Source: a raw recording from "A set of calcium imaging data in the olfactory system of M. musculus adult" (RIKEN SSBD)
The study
In vivo two-photon GCaMP imaging at several stages of the adult mouse olfactory system, comparing activity during nasal airflow (natural breathing, artificial sniffing or continuous flow) and during odors at several dilutions.

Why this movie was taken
It is one odor trial of many. A tracheotomized mouse receives artificial sniffing (one cycle per 0.6 s, inferred) and butyric acid 1:100 (inferred from the label) for 12 s. Onset is not recorded; about 55 s is inferred from signal timing in sampled trials, so it is approximate. The indicator is GCaMP3 (brighter when calcium rises) in mitral/tufted cells, inferred to be dendrites in glomeruli. Both panels show the same 505 x 24 µm strip (0.66 µm per pixel). Top: gray fluorescence, fixed contrast. Bottom: dF/F against the mean of 48-53 s, blurred 4 µm; black no change, red +30%, yellow +80%, white +150% or more, blue -25%, cyan -50%. Excerpt 48.0-75.9 s of 81 s; 253 frames, 0.111 s apart, each the mean of 3 scans. No motion or bleaching correction; detector offset not subtracted.

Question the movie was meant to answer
Does calcium in the strip change around odor exposure, and if so where, when, in which direction, and with any relation to the sniff cycle?

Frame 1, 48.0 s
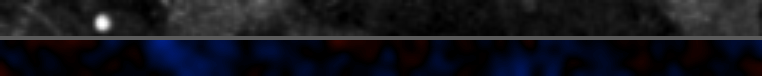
The strip crosses the input layer of the olfactory bulb, where each glomerulus gathers axons of sensory neurons that express one odorant receptor. Those axons release glutamate onto the apical tufts of mitral and tufted cells, and periglomerular and short-axon interneurons shape the result by inhibition. Calcium enters the tufts through glutamate receptors and voltage-gated channels, so GCaMP3 reports excitation there, smoothed over hundreds of milliseconds. Because the mouse is tracheotomized, the experimenter sets nasal airflow, and sensory neurons can respond to its mechanical force as well as to odor. The trial asks what butyric acid adds to that sniff-driven background.

Two finely textured patches, one near each end of the strip and roughly 65-85 µm across, are probably dendritic tufts of separate glomeruli, with weakly labelled tissue between them. The compact bright body, about 11 µm wide, is soma-sized, perhaps a strongly labelled juxtaglomerular tufted cell.

The system is at its pre-odor baseline, with most of the strip near its 48-53 s mean. The edge of the glomerulus nearer the bright body sits modestly below it, which could be the trough of a sniff-linked calcium fluctuation, but slight tissue movement could do the same, and one frame cannot separate them.

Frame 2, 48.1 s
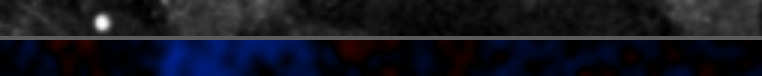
The tufts of the glomerulus nearer the bright body are probably losing calcium between two sniff-driven inputs. The modest deficit at its near edge has deepened slightly and now spans almost the whole patch, reaching just beyond its far margin, while the glomerulus at the other end and the bright body stay close to their means.

This weakens the movement explanation from the first note: a sideways slip should pair a loss at one edge with a gain at the other, yet this patch falls with one sign across its width. A focus shift would probably have dimmed the other glomerulus too, although a local one remains possible.

If the fall is real, extrusion and buffering are outpacing calcium entry as glutamate input wanes, and GCaMP3's slow unbinding would stretch the decline over several frames. A rebound within the inferred 0.6 s cycle, about five frames, repeated over later cycles, would support sniff coupling specific to this glomerulus.

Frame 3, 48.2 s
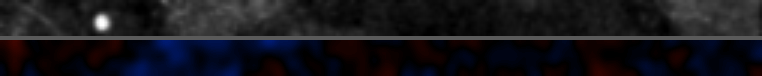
The tufts of the glomerulus nearer the bright body are probably regaining calcium, as the next sniff-driven glutamate input would produce. Their deficit has become shallower across most of the patch, and parts of its middle and far side are back near the 48-53 s mean. Recovery within one frame suits renewed calcium entry, because GCaMP3 usually brightens faster than it dims. It is the rebound I asked for, but it is partial and small, and a brief tissue shift that is now relaxing could look the same.

A weak deficit now also reaches past the glomerulus's near margin toward the bright body. That tempers my suggestion of a change confined to this glomerulus: periglomerular neuropil may share it, or noise and slight movement may contribute.

The other glomerulus and the bright body stay near their means. Sniff coupling still needs a rise above the mean and repeats about every 0.6 s.

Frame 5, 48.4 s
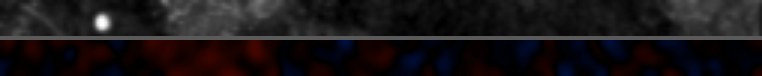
The tufts of the glomerulus nearer the bright body have passed from a calcium deficit to a modest excess, probably because sensory axons have delivered a new pulse of glutamate. The middle crosses the 48-53 s mean first and the near edge follows, leaving almost the whole patch slightly above it. This supplies the rise above the mean that the last note still lacked. Trough to excess takes about 0.3 s, half the inferred sniff cycle.

The other glomerulus stays near its mean, so the input, or the receptor type that feeds it, probably differs between the two. This precedes the inferred odor onset, so airflow force or background odor is the likelier drive than butyric acid.

The weak gain also spills past the near margin, where the deficit had spread, suggesting that neighbouring neuropil or out-of-focus tuft light shares the swing. A local focus shift that brings the tufts back into plane could still mimic it. A fall toward another trough near 48.7 s would favour sniff coupling, though rhythmic movement could repeat too.

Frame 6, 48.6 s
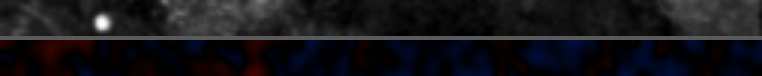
The tufts of the glomerulus nearer the bright body have lost their modest excess within about 0.1 s, falling from about 4% above the 48-53 s mean to the mean itself. Faint deficits now lie among weak gains, and one small excess is left toward the far side. The direction fits a fall toward the trough expected near 48.7 s, as glutamate release wanes between sniffs, but the trough itself has not arrived.

The speed does not rule out calcium. In beating heart cells GCaMP3 dims in about 0.2 s (PMC4630588), and this step is only about a third of the preceding climb from trough to excess. The bright body shifts by less than 0.3 µm, so a large slip is unlikely. Noise or a small focus change could still contribute, because the mouse breathes through its trachea and breathing or heartbeat could move the bulb independently of the artificial sniff.

Weak deficits also dot the tissue between the glomeruli and the other glomerulus, so this dimming is less specific than the earlier swing. Repeats locked to 0.6 s would settle the sniff reading.

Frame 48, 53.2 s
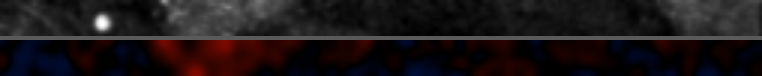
The tufts of the glomerulus nearer the bright body are still in their pre-odor rhythm, probably being excited by each artificial sniff. Across the interval their signal swings with a period of about 0.60 s, mostly from 6-9% below the 48-53 s mean to as much as 8% above it, then up to 13-15% above it at 52.0 and 52.6 s. In the latest cycle they fall to a slight deficit by 52.9-53.0 s and climb again to about 8% by 53.1-53.2 s.

Sensory axons probably release glutamate during airflow; in other work about half of all glomeruli receive airflow-driven axon input (PMC13116878). Calcium clearance and perhaps periglomerular inhibition would then lower the signal. The other glomerulus follows the same rhythm at only about a fifth of the size, and the tissue beside it at about a third, suggesting weaker airflow-driven input there or a small shared imaging component.

Troughs still return to or below the mean, giving no sign of a sustained odor response. The bright body moves by less than 0.1 µm in this rhythm, which makes rhythmic movement an unlikely source, although without an airflow trace the link to the sniff rests on the period.

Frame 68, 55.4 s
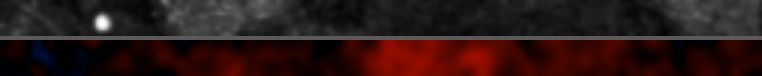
A group of mitral/tufted dendrites between the two bright glomeruli has probably begun responding to butyric acid: their GCaMP3 signal jumps to roughly 15-20% above the 48-53 s mean within one frame, after only weak flicker through 55.3 s. Such an abrupt rise suits many sensory axons of one receptor type releasing glutamate together on the first odor-laden sniff, and it falls near the inferred onset of about 55 s. The gain spans roughly 85 µm, so the tissue I called weakly labelled probably contains a dim glomerulus. Its low resting signal also inflates dF/F.

The rhythm of the glomerulus nearer the bright body falters first. Its pulse due near 53.8 s is almost absent and the tufts sink to about 13% below the mean at 54.1 s. The bright body jumps by about 1 µm at 53.3-53.5 s, so movement may contribute. Small pulses return at 54.4 and 55.0 s, and after a dip at 55.2-55.3 s these tufts now stand about 5% above the mean, no more than their usual swing. The faint gain across most of the strip may be scattered light, neuropil or a small focus shift, but none easily explains the central peak. One frame cannot show persistence; renewed rises with later sniffs would.

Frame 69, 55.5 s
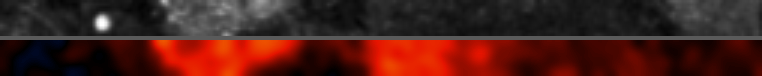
The mitral/tufted tufts of the glomerulus nearer the bright body have now joined the response, rising from about 5% to about 30% above their 48-53 s mean in one frame. Fine structures brighten in place, which argues against a sideways slip, and the rise clearly exceeds the earlier sniff swings, which reached at most about 15%. Butyric acid therefore probably adds receptor-driven glutamate input to this glomerulus, on top of its airflow rhythm.

The central group started first and has now climbed from about 15% to about 30%. A lag of about 0.1 s could reflect differences in receptor sensitivity or in inhibition, although one frame barely resolves it.

The weakly changed tissue between them suggests two separate inputs. The far glomerulus gains only slightly, about 6%, and the bright body shows no clear rise, so a general focus shift is unlikely. Persistence over later sniffs remains untested.

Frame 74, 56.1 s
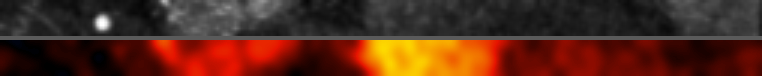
Both responding glomeruli are now being driven sniff by sniff. The central tufts sink from about 35% to 20% above baseline by 55.9 s, then rise again to about 45% at 56.0 s and 65% at 56.1 s, roughly 0.6 s after their first rise. The glomerulus nearer the bright body peaks near 50% at 55.6-55.8 s, halves by 56.0 s and is only starting up again at 56.1 s. The central group has thus led by about 0.1 s twice, so the lag is probably real, perhaps from receptor kinetics or inhibition.

At 56.0 s one glomerulus falls while the other rises, which a shared focus shift would not readily produce. The larger second central pulse probably reflects odor building up in the nose, added to calcium left from the first; the dim baseline still inflates its dF/F.

The near glomerulus loses half its gain within about 0.2 s, so GCaMP3 can follow calcium between sniffs here. The far glomerulus gains only about 7%, and the bright body shows no clear response.

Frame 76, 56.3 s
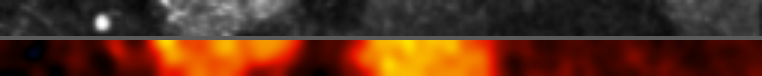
The two responding glomeruli are now in different phases of the same sniff. The central tufts reach about 75% above the 48-53 s mean at 56.2 s and ease to about 65% by 56.3 s, while the glomerulus nearer the bright body climbs steadily from about 25% to 50%, with its near edge higher still. Its sensory axons are probably still driving calcium entry after input to the central tufts has begun to wane, so the lag now extends to the peak. Slower receptor activation or later odor arrival could produce this, as could different local inhibition; the movie cannot choose.

The second pulse in the lagging glomerulus already matches its first, consistent with sustained odor drive. The weak gain between the central and far glomeruli, about 14% at 56.1 s, fades by roughly a quarter while the central tufts are as strongly raised as before. Light scattered from them therefore explains it poorly; weakly driven dendrites there, shared neuropil activity or a slight focus change is more likely.

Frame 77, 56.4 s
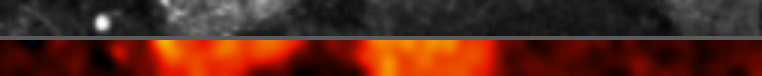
The tufts of both responding glomeruli are now losing calcium together, probably because glutamate release is waning between sniffs while extrusion and buffering continue. The central group falls from about 65% to just under 50% above the 48-53 s mean. The glomerulus nearer the bright body turns from its climb to a fall, from about 50% to 40%, though its near edge stays higher.

Its peak at about 56.3 s trails the central one by about one frame, much like the lag at onset. That fits a short delay in odor-driven input better than a much longer drive. The peak also comes about 0.6 s after its first, supporting sniff locking.

The simultaneous fall alone could reflect focus, but the far glomerulus barely changes, and tissue on the other side of the bright body edges upward to about 7%. Whether calcium returns to baseline before the next sniff, due near 56.6-56.7 s, will show how far pulses add up.

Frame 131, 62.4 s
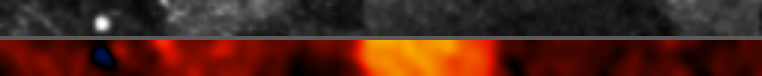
The two glomeruli have diverged while butyric acid is presumably still present. The central tufts pulse with every sniff, about ten times since 56.4 s; in the latest cycle they rise from about 55% above the 48-53 s mean to about 90% at 62.1-62.2 s, then return to 55-60%. Their trough stays well above the 20% of 55.9 s, so calcium entry is probably renewed before clearance is complete, and pulses ride on a sustained elevation.

The glomerulus nearer the bright body has lost much of its odor gain: its peaks fall from about 50% to 30% by 58.1 s, hold there, and in the latest cycle it swings only from about 10% to 24%. Receptor adaptation, presynaptic inhibition of its axons or lateral inhibition could explain this. Its pulse still peaks 0.1-0.2 s after the central one.

A third group has joined in. The tissue beyond the bright body, crossed by a thin dendrite-like process, now pulses to about 15% with each sniff, but roughly 0.3 s after the central peaks, when the central tufts are at their lowest. Scattered light from them cannot do that; dendrites that receive later or inhibition-delayed input could. The bright body itself has an off-centre deficit and has shifted by a few tenths of a micrometre, so slight drift explains it better than inhibition.

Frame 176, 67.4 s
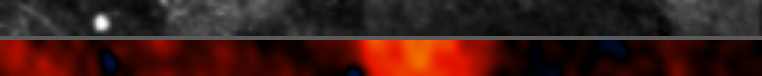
The central tufts held their sniff response through most of the interval and are now losing calcium, probably as butyric acid leaves. Every pulse since 62.4 s reaches about 85-93% above the 48-53 s mean, and the latest still reaches 87% at 66.9 s, so the receptors and synapses driving them have adapted little.

The signal then falls to about 40%, below the earlier troughs near 50-55%. At 66.8 s, nearly one sniff earlier, it already stood near 75%; a comparable rise has not yet come. That suggests a missing odor-driven pulse, fitting an inferred end near 67 s, but frame timing is coarse and the next sniff must confirm it.

The glomerulus nearer the bright body keeps its weak swing, from about 7% to 25% at 67.2 s, roughly two frames behind the central peak. Its adaptation or inhibition has therefore plateaued. Its pulses still come roughly 0.1 s later in the cycle than its pre-odor rhythm predicts, so airflow alone is probably not driving it. The tissue beyond the bright body again rises as the central tufts fall, to about 15%. The bright body's off-centre deficit persists without clearly following sniffs, further favouring slight drift over inhibition.

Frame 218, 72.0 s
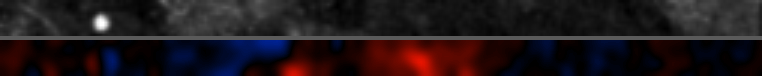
Butyric acid has probably left the nose, and the dendrites answer its departure in different ways. The central tufts never make the pulse due near 67.5 s; they drop to about 20% above the 48-53 s mean by 67.8 s and ease to about 15% by now, with no clear sniff pulse. The remainder could be slow calcium clearance, traces of odor or weak lasting excitation, though their dim baseline makes a slight focus change another candidate.

The glomerulus nearer the bright body does the opposite at odor end. It rises to about 30% at 67.7 s, above the roughly 25% of its last odor pulses, then gives smaller pulses until about 69 s. The tissue beyond the bright body rises with it to about 24%, its highest level, along its thin oblique process, and is back near baseline by about 69.5 s. The far glomerulus and bright body do not share the rise, so a focus shift explains it poorly. Release from inhibition, or odor passing through lower concentrations as it clears, could cause it; some juxtaglomerular neurons in other work also fire calcium at odor offset (PMC3578271).

The near glomerulus then swings around a lower level, from about 8% below its mean at 71.6 s to near it at 71.8-71.9 s. Airflow probably drives it again. Adapted sensory neurons, lingering inhibition or drift of about half a micrometre, which pairs gains and deficits at its far margin and around the bright body, could lower the level.

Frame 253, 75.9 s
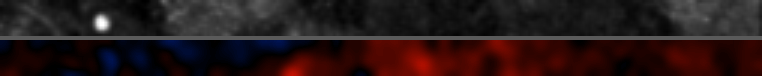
The tufts of the glomerulus nearer the bright body have settled back into their pre-odor rhythm, probably driven again mainly by airflow. Their level first sinks further: troughs reach 9-10% below the 48-53 s mean at 72.2 and 72.7 s, and the pulse between them does not reach the mean. Peaks then recover to 9-12% above it at 73.7-74.8 s. In the last cycle they stand about 5% above the mean at 75.3-75.5 s, fall to about 6% below it by 75.8 s and start recovering at 75.9 s. This trough comes about 4.2 s, or seven inferred sniffs, after the one at 71.6 s, so the timing holds. Fading adaptation or inhibition could lift the level this way; continued bleaching alone would not.

The central tufts remain about 10% raised, less than at 72.0 s, with no clear sniff pulse. GCaMP3 clearance should be finished roughly 9 s after the inferred odor end, so trace odor, weak lasting excitation or drift is likelier. The fixed gain at the near glomerulus's far margin and the bright body's off-centre deficit both persist, favouring drift. The far glomerulus gains about 6% in the last frame only, which is too brief to read as a response.

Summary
Sensory axons expressing one odorant receptor converge on a glomerulus and release glutamate onto mitral/tufted tufts there. GCaMP3 reports the resulting calcium entry, and each artificial sniff can deliver a new pulse. Before odor, the glomerulus nearer the bright body swung modestly with a period of about 0.60 s, probably driven by airflow, while the central tufts only flickered. The central group rose at 55.4 s and the near glomerulus at 55.5 s. From 56.1 s the central tufts carried a pulse with every sniff on a sustained elevation, with peaks of about 75-94% and troughs near 50%. The near glomerulus peaked near 50% early but swung only about 10-24% by 62.4 s, consistent with adaptation or inhibition. Tissue beyond the bright body pulsed to about 15%, out of step with the central tufts. Central pulses stopped after 66.9 s, about 12 s after onset, and most of the gain was gone by 67.8 s. Just then the near glomerulus rose briefly to about 30% and the tissue beyond the bright body to about 24%. By 75.9 s the near glomerulus had regained its baseline rhythm, while the central tufts stayed about 10% raised.

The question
Calcium clearly rises around odor exposure. The central tufts gain strongly from 55.4 to about 67.3 s; the near glomerulus gains mainly early and again briefly at odor end. The tissue beyond the bright body gains weakly and late in each cycle. The far glomerulus gains only about 5-7%, and the bright body's small deficit is probably drift. Frames at 55.5 and 62.4 s show the rise and the divergence; 72.0 and 75.9 s show the return. The near glomerulus repeats every 0.60 s before, during and after odor and the central tufts do so during it, which relates the response to the sniff cycle, but no airflow trace fixes the absolute phase. Three repeat trials of the same field show the same order of events. Assigning the response to butyric acid still rests on inferred timing without a blank control, and the central residue at the end, which the repeats share along with the drift, remains unexplained.

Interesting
1. The central tufts keep their pulses for 12 s while the near glomerulus loses much of its odor gain. Receptor adaptation, presynaptic inhibition or lateral inhibition could explain this. The divergence is certain here and recurs in the repeats; its cause is not known. Imaging axons and tufts together while blocking GABA-B receptors, across dilutions, would help separate them.

2. Each group has its own place in the sniff. The near glomerulus peaks about 0.16 s after the central tufts throughout the odor, and the tissue beyond the bright body about 0.3 s after them. The near glomerulus also runs roughly 0.1 s later than its own airflow rhythm before and after odor, so butyric acid probably shifts its timing as well as its strength. The lags recur in the repeats, so confidence in them is high; the shift is less certain because it depends on the fitted period. Receptor kinetics, odor arrival or inhibition could set them, a possible identity cue. Faster scans with recorded airflow and varied concentration would test it.

3. The near glomerulus and the tissue beyond the bright body rise at 67.6-67.8 s, as the central tufts fall. Release from inhibition or a passing low concentration during odor clearance could cause this offset response. It appears in all the repeats, so it is probably real, but its cause is a guess. Varying odor duration, recording odor concentration in the nose and blocking inhibition could decide.

